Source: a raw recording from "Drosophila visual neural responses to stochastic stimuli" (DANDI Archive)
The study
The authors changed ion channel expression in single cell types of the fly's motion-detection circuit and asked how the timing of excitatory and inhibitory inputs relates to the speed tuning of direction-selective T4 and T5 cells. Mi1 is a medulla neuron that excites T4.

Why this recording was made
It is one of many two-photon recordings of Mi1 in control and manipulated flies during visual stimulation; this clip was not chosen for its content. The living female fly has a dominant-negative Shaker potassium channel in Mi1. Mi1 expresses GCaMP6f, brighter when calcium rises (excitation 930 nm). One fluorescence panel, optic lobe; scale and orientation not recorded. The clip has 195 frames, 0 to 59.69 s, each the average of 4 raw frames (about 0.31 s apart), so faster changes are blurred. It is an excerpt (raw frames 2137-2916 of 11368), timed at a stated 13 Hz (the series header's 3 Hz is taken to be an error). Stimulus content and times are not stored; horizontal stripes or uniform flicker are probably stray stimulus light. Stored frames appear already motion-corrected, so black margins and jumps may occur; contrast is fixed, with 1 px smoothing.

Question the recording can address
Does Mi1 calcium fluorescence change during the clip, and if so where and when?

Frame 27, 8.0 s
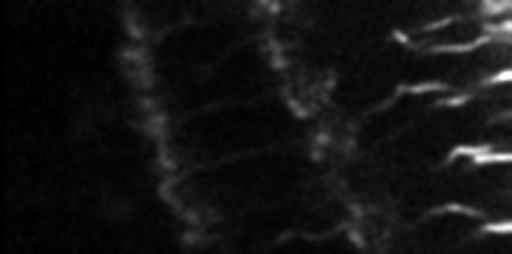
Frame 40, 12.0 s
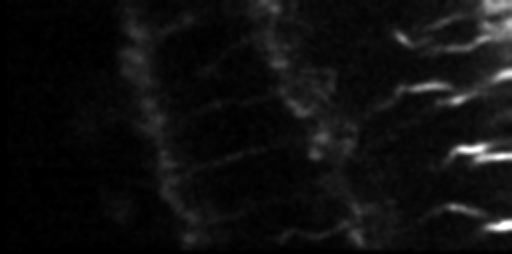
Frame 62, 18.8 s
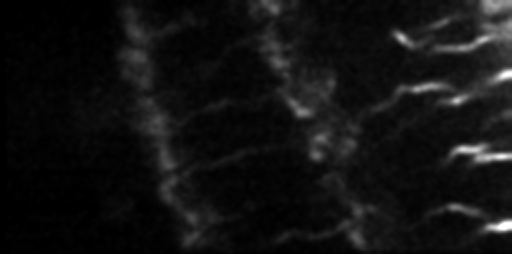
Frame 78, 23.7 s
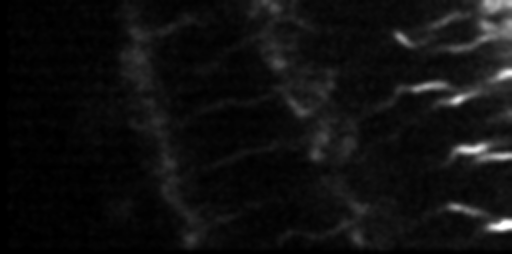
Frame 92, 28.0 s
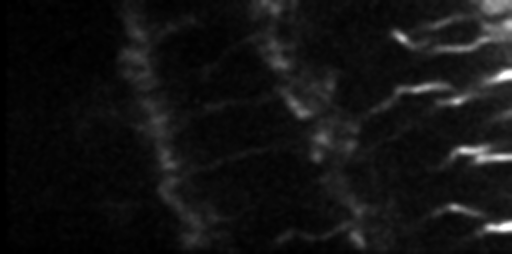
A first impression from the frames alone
Faint horizontal banding seems commoner when Mi1 arbors are dim, so it may mark the missing stimulus phase. Seen: thin horizontal stripes are faintly visible in many low-phase frames (about 4.9, 6.8, 13.5, 16.9, 25.5, 27.1, 33.8-34.5, 45.8, 54.5 and 56.0 s). They seem weaker or absent in many raised-phase frames (1.5, 8.0-8.3, 28.9, 39.7, 57.8 s). Stripes also seem present at 42.5 and 52.6 s, just around the falls in arbor fluorescence. Background: stripes are probably stray stimulus light. Inference: the banding could recover stimulus timing from the recording itself and show whether the Mi1 steps follow light. The polarity would need explaining, because Mi1 is an ON cell and should be low in darkness. The low phase might contain a flickering or patterned display, or the stripes might be scanner noise that shows more easily when tissue is dim. This is an impression from low-contrast sheets and needs measurement.

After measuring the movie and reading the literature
Stray projector stripes reveal hidden visual stimulus timing
Faint stripes in the empty part of the image come and go every five seconds in all six fly recordings, most likely because projector light leaks into the detector as a stripe pattern while the screen is steady and irregularly while it flickers, so the recording itself hints at when the fly was stimulated.

Mi1 is an ON neuron that feeds the motion-sensitive T4 cells. Here its arbors brighten and dim every few seconds, and the first reader suspected that faint stripes in the empty background mark the stimulus phase. The pixels support this, but the stimulus log and the paper could not be checked, so the cause is inferred.

What is seen. In a cell-free margin, 11 of 11 sampled dim frames have stripe amplitude 17-26 raw units and 6 of 6 bright-phase frames 1.5-5.6. The stripes follow a 10.03 s square wave, about five seconds on and five off, far better than shuffled data (r 0.82 vs at most 0.41). The 'exceptions' at 42.5 and 52.6 s are frames where stripes are on while arbors are still fairly bright.

The stripes are not just easier to see when tissue is dim. They add nearly equally to dark and brighter pixels, and within each phase of the main movie do not track arbor brightness. All 6 of 6 movies show the same gating, including the control, whose mean arbor signal does not follow it. Dim arbors accompany stripes clearly in only 3 of 6, weakly in 1, and not in 2.

What each phase may be. When stripes weaken the background does not go dark: its mean changes by about 4% or less, yet it fluctuates 1.9-3.9 times more in 6 of 6 movies. Its row correlation extrapolates to zero near 30 ms in 5 of 6 and 38 ms in 1. Stripes repeat at about 180 Hz, if 127-128 lines fill a 13 Hz frame. A simulation including the four-frame averaging gives this contrast from steady grey pulsed at 180 Hz versus unpulsed random light redrawn every 33 ms. DLP projectors encode brightness by mirror on-time, and leaked stimulus light is a known artefact (the nearest paper); the dataset title says 'stochastic stimuli'.

Against this, the flicker phase keeps more stripe than simulated (27% vs 7%), pulsed random light would keep its stripes, the autocorrelation is not zero by 30 ms in two movies, and a light-to-arbor correlation did not cleanly show ON polarity. A constant-luminance pattern during stripes is not excluded.

The polarity puzzle then has a simple answer: Mi1 may be low in unchanging light, not darkness. Background-subtracted arbors are 29% higher in the flicker phase, in 6 of 6 cycles of this movie, and image shift does not explain it; focus is not fully separated.

It is an instrument artefact exposing an ordinary sensory response. What is new is only its use as a clock for these six clips. Differences between flies (+62% to -13%, one control) are a lead.

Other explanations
1. Constant scanner or electronic noise seen more easily when tissue is dim (about 2%). For: stripes coincide with dim arbors in main. Against: margin amplitude changes 3-4-fold in main; within each phase it is unrelated to arbor brightness in main (rho -0.10, p=0.33; +0.19, p=0.07), though one weak within-phase correlation occurs in the control (-0.21, p=0.04); the control has equally strong gating (16.0 vs 4.4) with no mean arbor change (AUC 0.53).
2. Display scaling, clipping, compression, averaging or excerpting (about 1%). Contrast is fixed within a movie; clipped margin pixels are fewer in the striped phase (9.6% vs 14.6%); stripes also lie over unclipped tissue. Averaging 4 frames and smoothing weakens stripes but, in simulation, does not remove steady 180 Hz stripes. Excerpting limits the count to about six cycles per movie.
3. Striped phase is a constant-luminance pattern or grating, not plain grey (about 8%). Not excluded. A random or dark striped phase is disfavoured: its background relative SD is 0.04-0.08 vs 0.13-0.21 and its mean equals the other phase.
4. Stray light adds the arbor change (below 3% in main): background-subtracted arbors still change 29%, in 6 of 6 cycles.
5. Motion or focus (below 3% for stripes). Main: shift means differ by about 0.1 px; regressing shift out leaves the arbor AUC 0.14 vs 0.13. Against a clean result: the image-detail index does differ between phases (AUC 0.85 main, 0.10-0.71 others); it also changes when cells change brightness, so focus is not separated. rec_15982376 moves several px (median 4-6), so its arbor trace is unreliable; rec_15983021 has a phase-linked shift of about 0.5 px.

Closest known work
Nearest: PMC6783264 (opened, passages): stimulus light reaching photodetectors makes imaging artefacts, and a DLP LightCrafter encodes brightness by mirror on-time and PWM. Same: mechanism. Different, and all that is left: reading the stimulus phase back from stripes in these six deposited Mi1 clips.
PMC9041195 (opened): stimulus light artefacts in two-photon images; prevention by line-synchronised LEDs.
PMC7515906 (opened): Drosophila two-photon plus DLP projector, filters against bleed-through; no phase read-out.
PMC8371135 (opened): Drosophila imaging with LightCrafter, ternary noise after 3 s grey; other lab, rates and cells.
PMC13211874 (opened): Mi1 GCaMP6f gives a transient then plateau at light onset; supports ON biology, no stray-light timing.
PMC10082110 (opened): DLP light contains 60 Hz, 120 Hz and a further fast component; different projectors.

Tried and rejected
Frame-to-frame stripe phase locking: not constant (R 0.05-0.12), so no alias frequency. Frozen noise: background sequences do not correlate across cycles (mean r -0.12 to 0.15). Light-to-arbor cross-correlation as ON test: positive at lags 0-1 in the flicker phase (mean 0.26, 0.22) but also in the striped phase (0.14, 0.20), so tissue signal leaking into the dark mask is not excluded; not used. Arbor dimness as a general stripe marker: fails in 2 of 6 movies. Image-detail index as focus test: inconclusive. A check failed on a software argument and was rerun. The full 11368-frame file was unavailable.

